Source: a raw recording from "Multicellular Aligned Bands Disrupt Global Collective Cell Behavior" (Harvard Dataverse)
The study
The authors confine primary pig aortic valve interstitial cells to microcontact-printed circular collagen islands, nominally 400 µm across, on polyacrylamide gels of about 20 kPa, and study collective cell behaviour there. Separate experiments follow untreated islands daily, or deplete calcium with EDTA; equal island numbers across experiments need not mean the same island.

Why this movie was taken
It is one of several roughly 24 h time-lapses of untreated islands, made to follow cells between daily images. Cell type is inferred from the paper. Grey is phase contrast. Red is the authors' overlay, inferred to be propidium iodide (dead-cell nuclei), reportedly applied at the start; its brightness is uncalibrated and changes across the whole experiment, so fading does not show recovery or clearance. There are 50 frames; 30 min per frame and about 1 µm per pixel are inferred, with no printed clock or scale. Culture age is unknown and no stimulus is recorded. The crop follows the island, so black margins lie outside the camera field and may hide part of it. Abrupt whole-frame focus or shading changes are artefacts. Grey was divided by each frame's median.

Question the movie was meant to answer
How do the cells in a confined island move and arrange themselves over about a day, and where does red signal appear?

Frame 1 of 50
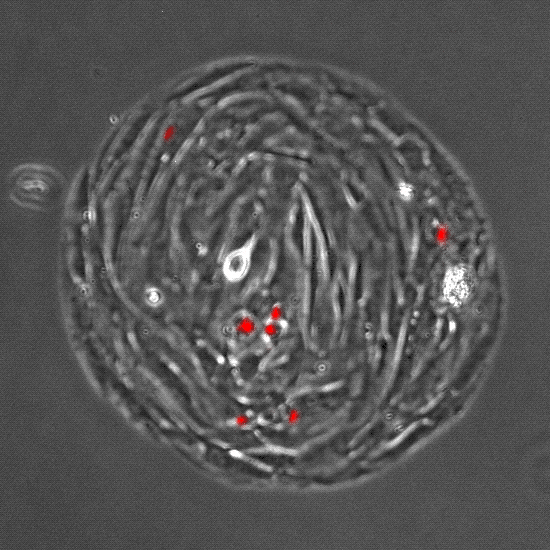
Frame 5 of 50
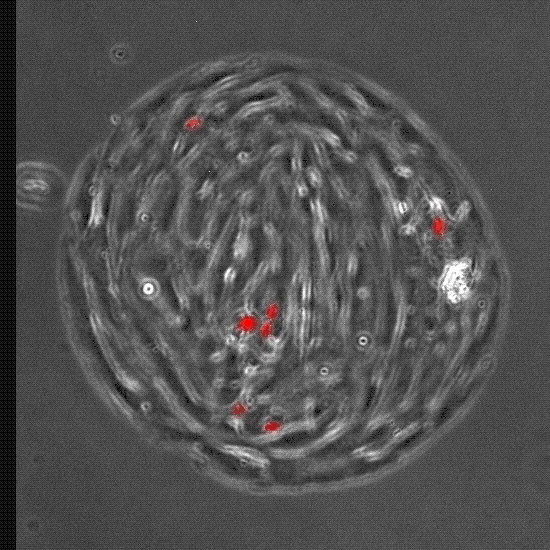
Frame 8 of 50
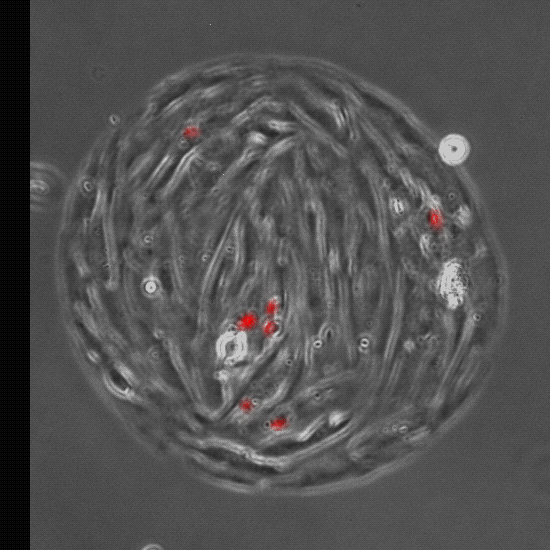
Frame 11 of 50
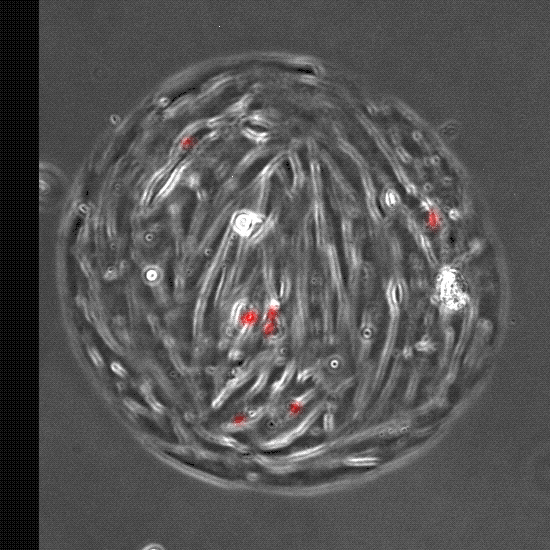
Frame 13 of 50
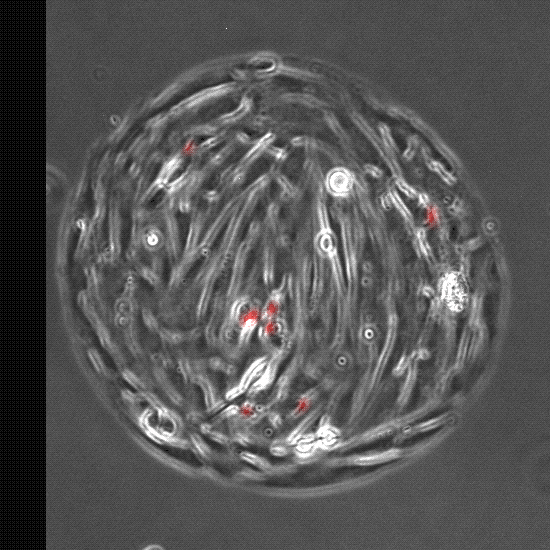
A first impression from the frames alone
The core alignment axis tilts one way while its central markers stay put. Early frames show a nearly symmetric arch over a parallel core. By frames 43-50 the core spindles lean about 15° in one sense, the convergence point lies toward one flank and the arch end is displaced the opposite way, yet the central dead nuclei barely move. The alignment field can therefore turn without the layer turning with it, through cells re-spreading at a slightly different angle. Other spindle-cell types show handed tilts on patterned adhesive surfaces, so a chiral bias is possible. A single island cannot separate a handed tilt from random drift of two defects.

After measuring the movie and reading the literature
Core cell axis turns while rim stays circular
In one of four round islands of heart-valve cells, the shared long axis of the central cells clearly turned about 13 degrees clockwise over roughly a day while the edge cells kept following the rim; the other three islands drifted the same way by smaller amounts that chance alone could give.

Two tests that the reader's interpretation needs were not met. Handedness needs many islands, known image orientation and an actin or myosin perturbation, none of which is available. The claim that the alignment turned without the layer has evidence on both sides.

The lean itself is real in this island. Elongated valve cells follow the rim and lie parallel in the core, so the pattern holds two comet-like defects. The core axis goes from 84° to 71° on screen, clockwise, in 8 of 9 successive steps, and a second estimator agrees at every scale and core placement and on both sides of the refocus. It is not only an averaging effect: 82% of points in the inner core turned clockwise. Landmarks do not rotate and the rim stays roughly tangential, so neither camera nor whole island turned. The upper defect slides to the right flank while the lower keeps its bearing and moves outward. Whether the turn exceeds an unbiased walk depends on block length (p 0.02 to 0.25).

The central dead nuclei stay within about 5 px, but so near the centre a 13° turn would move them only about 11 px. The other four of five markers wander 29 to 63 px; as a set they do not rotate (+1.2°), which favours the reader. Optical flow says the core turned -12.7°, which goes against the reader, and a synthetic control shows that cells turning in place would not give this. The same control shows that cells gliding both ways can fake several degrees, and in three of three other islands flow and alignment turn in opposite senses. I leave this undecided.

On handedness, the other three islands also drift clockwise by 8 to 11°, but none is distinguishable from chance alone; pooled over four, p runs from 0.057 to 0.004 with block length. Against a bias, their turn stops or reverses in the second half, outer zones in two islands turn the other way, and rim tilt has no shared sign. Islands may share a dish.

I read this as slow reorientation of a confined nematic core inside a tangential rim, probably because a disc does not fix the axis; the mechanism is inference. The two-defect disc state is established (PMC8767198), as is handed tilt in other patterned cells. What is left as new is a measured turn of that axis over about a day in one valve-cell island, and the source paper could not be opened to check whether it reports it. A clockwise bias remains possible, at roughly one in five.

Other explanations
1. Handed (chiral) bias. Deciding test (many islands, known image handedness, actin or myosin perturbation) cannot be run here. For: 4/4 same sign and the pooled p above. Against: 0 of 3 others significant alone; second halves stop or reverse; in 7-1 and 9-1 the 0.6-0.9R zone turns the other way (medians +3.6° both), and in 9-1 so does 0.35-0.6R (+1.7°); rim tilt has no common sign (-0.3, -4.7, +1.1, -5.7°). About 0.2.
2. The core material turns locally, rather than cells re-spreading in place. For: flow -12.7° in main matches the tilt; in a synthetic control, rods turning in place give about 0° of flow rotation while a rigid turn of -5.4° reads -5.4 to -5.5°, so in-place turning does not explain the flow. Against: rods gliding both ways along their axis with no turn read -0.5 and -3.8° over 20 steps, so gliding cells could fake several degrees; dead nuclei show +1.2°; flow misses the lower-left nucleus by about 80 px; in 3 of 3 other islands flow is +9 to +10° while alignment turns clockwise. About 0.5.
3. Whole-island or camera rotation: landmarks and rim against. Below 0.02.
4. Refocus or contrast artefact: similar turn in both halves, two estimators. Below 0.05.

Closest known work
Nearest opened: PMC8767198 (passages), theory of spindle-cell alignment in discs, reviewing Duclos et al. 2017 (not opened). Same: cells tangential at the edge, two +1/2 defects, predicted radius about 0.67R. Differs: equilibrium positions; no turning of the axis over time in the passages read. Left as new: a measured slow turn of the axis in one valve-cell island.
PMC6190404 (opened, passages): C2C12 myoblasts tilt with one handedness to stripe edges, weaker on soft substrate. Differs: stripes, 12 h fixed time, other cell type.
PMC10942803 (opened, passages): C2C12 rings align counterclockwise, reversed by latrunculin A. Differs: rings, tilt to the tangent, not a drift of a disc's axis.
PMC12677580, PMC9585451 (abstracts only): handed alignment in other patterned cells.
PMC10372565 (abstract only): fibroblasts at imposed integer defects.
A valve-cell chirality search found nothing on point.

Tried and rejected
Camera or crop rotation: rejected; main's landmarks were misplaced in a check and redone in a check, and the left halo is lost in the black margin in some frames. Refocus artefact: rejected. Averaging artefact (defects crossing the core shifting the mean): not sufficient, since 82% of inner-core points turn clockwise. Rim tilt as a handedness measure: no common sign. Optical flow as proof of material rotation: passes rigid and in-place controls but is biased by gliding and disagrees with alignment in the other islands. My first draft dismissed it as partly seeing alignment; the in-place control contradicts that, so the reason is corrected. Central nuclei as proof of a non-rotating layer: too near the centre. An earlier hand-combined z of -2.7 is replaced by the sign-flip test.

